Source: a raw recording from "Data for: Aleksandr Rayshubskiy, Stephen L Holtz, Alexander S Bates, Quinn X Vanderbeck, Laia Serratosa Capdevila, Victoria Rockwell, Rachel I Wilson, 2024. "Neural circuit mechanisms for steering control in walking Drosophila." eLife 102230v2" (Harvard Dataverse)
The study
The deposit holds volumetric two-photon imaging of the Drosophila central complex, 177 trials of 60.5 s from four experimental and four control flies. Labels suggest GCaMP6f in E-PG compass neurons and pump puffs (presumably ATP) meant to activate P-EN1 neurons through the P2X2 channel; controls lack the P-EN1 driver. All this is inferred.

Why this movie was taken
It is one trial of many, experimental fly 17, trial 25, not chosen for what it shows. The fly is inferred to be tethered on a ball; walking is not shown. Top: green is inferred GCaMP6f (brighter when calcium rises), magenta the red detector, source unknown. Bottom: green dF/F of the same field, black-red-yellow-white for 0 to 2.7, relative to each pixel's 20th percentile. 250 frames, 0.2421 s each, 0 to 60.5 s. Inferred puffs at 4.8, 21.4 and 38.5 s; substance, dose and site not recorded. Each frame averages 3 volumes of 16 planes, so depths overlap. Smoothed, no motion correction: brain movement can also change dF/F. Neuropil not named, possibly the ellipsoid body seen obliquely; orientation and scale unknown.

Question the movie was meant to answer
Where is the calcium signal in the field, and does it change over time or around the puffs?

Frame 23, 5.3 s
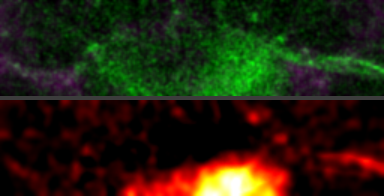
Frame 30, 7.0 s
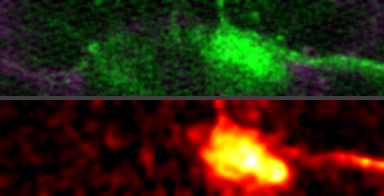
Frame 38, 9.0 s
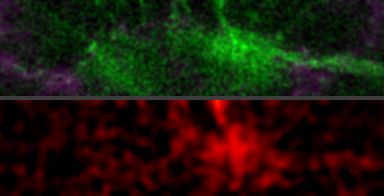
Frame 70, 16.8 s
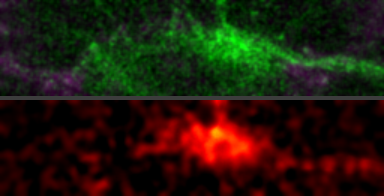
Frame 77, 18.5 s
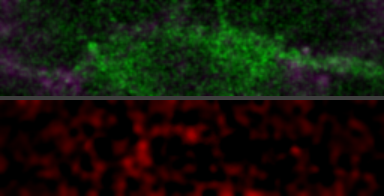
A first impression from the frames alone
Three different starting states converge on the same low E-PG sector after each inferred puff. Seen: by 5.3, 22.4 and 39.1 s the low arbors reach the top of the dF/F scale. The starting states differ: silence, a midline bump already weakening, and weak diffuse activity. Strong low-arbor activity is not seen far from puffs. Known: offset P-EN input should displace a bump relative to where it is. Inference: a strong local P-EN1 drive may set an absolute position and override or ignite the ring, instead of adding a fixed step. The number of events is only three, and walking is not shown.

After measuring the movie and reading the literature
Puffs send compass activity to one spot
In two flies, 15 of 17 drug puffs moved the patch of activity in the brain's compass to nearly the same place for that fly, an effect the authors already describe in their Methods.

Two tests that the claim needs could not be completed. Ball rotation is not in the movies, so turning cannot be ruled out as a contributor. And where the starting position is well defined, there are too few, too similar starts to separate a reset from a fixed step.

The compass neurons of the fly (EPG) hold one patch, or bump, of activity on a ring. The first reader saw that after three puffs activity appears in the same low sector, and proposed that strong PEN1 drive sets an absolute position.

The observation holds in 3 of 3 puffs in the main movie: wedge dF/F 4.1, 5.8 and 4.7 at the lower right edge, within about 0.3 s of the puff, against at most 0.45 at other times. The starts were less different than described: before puffs 2 and 3 midline activity was already drifting that way, and 'silence' before puff 1 means only no bump in view.

Across four experimental movies from two flies, 15 of 17 puffs reach the fly's own landing sector. One of the other two began there and one failed. In fly 19, with the whole ring visible, landings have circular SD 19.5 degrees, starts 49 and shifts 47, and no set of 4000 pseudo-puffs was as concentrated; the result does not depend on ellipse placement. Averaging and smoothing cannot make a puff-locked sector, and image motion is under 1 px in fly 17, though up to 4.6 px in fly 19 trial 1.

What goes against a reset: clear starts in fly 19 are nearly as clustered as landings (R 0.90 and 0.93, n = 7), and the slope interval there, -0.56 to 1.88, includes a fixed step. The landing sector was active once without a puff, 1.73 at 10.2 s. Control puffs were followed by small rises in 8 of 9 cases and a 32-degree shift in one, and the control's lower ring is not imaged.

In 4 of 11 fly 19 puffs the old bump fades while the new one appears, with the arcs between dim. Each frame averages 0.24 s, so a fast sweep could look the same.

The best reading is a fixed landing place per fly, set by the pipette site (about 85%). PEN1 as the cause, and the site near one bridge glomerulus, come from the source Methods, not the pixels.

The paper already reports it: the bump 'tended to jump to the same location in every trial', which the authors used to time puffs for large jumps. What is left is numbers for a stated fact, in two flies.

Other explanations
1. Fixed angular step: disfavoured, because shifts vary more than landings (47 against 19.5 deg, n = 11; 38 against 22, n = 7), but not excluded where starts are clear. About 7%.
2. The fly's own turn, or ongoing bump drift, to a favoured sector: puffs 2 and 3 of the main movie, and fly 19 at 43.4 s (activity at 112 deg 0.1 s before the puff), were already moving there; fly 19's landing sector also lights up without a puff (1.73 at 10.2 s; 3.3% of far frames above 1 in trial 6, none in trial 1). But landing concentration exceeded all 4000 pseudo-puff sets. Not testable with walking. About 5% as the main cause.
3. ATP or pressure acting without PEN1, or movement: control bump moved -1 to -7 deg by peak picking, and 0 to +32 deg by fixed window, the +32 as the bump faded. Small rises followed 8 of 9 control puffs (for example 0.43 to 0.76), so a weak nonspecific effect is possible, far below 3-6 in experimental flies. Image shift reached 4.6 px in fly 19 trial 1, under 1 px in fly 17. About 3%.
4. Experimenter timing: the authors timed puffs to get large jumps. This narrows starts and weakens the test; it does not itself produce a common landing.

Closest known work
PMC12279373 (source, opened): the nearest known result. Same data type; states the same-location jump in words. Left as new: only the numbers here (landing spread against start and shift spread in one fly) for a stated fact.
Green et al. 2019 (cited there as the published procedure): not found in the open search, not opened; may show more.
PMC5440168 (opened): EPG responses to PEN activation in dissected brains; no reset test.
PMC10881397 (opened): ATP/P2X2 in the bridge but in PFL2 cells.
PMC5529380 (abstract only): ring-circuit model.

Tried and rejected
Nine-puff slope: withdrawn as evidence, puffs were chosen after viewing and several starts were weak. Peak-picked landing test: replaced by a fixed window, all 11 puffs and puff-free pseudo-puffs. Fly 17 in the slope test: not used, ring truncated at the landing sector. fly19_trial11 as a no-puff comparison: only bands. Control as a strict test: weak, lower ring out of field and no bump until about 33 s.

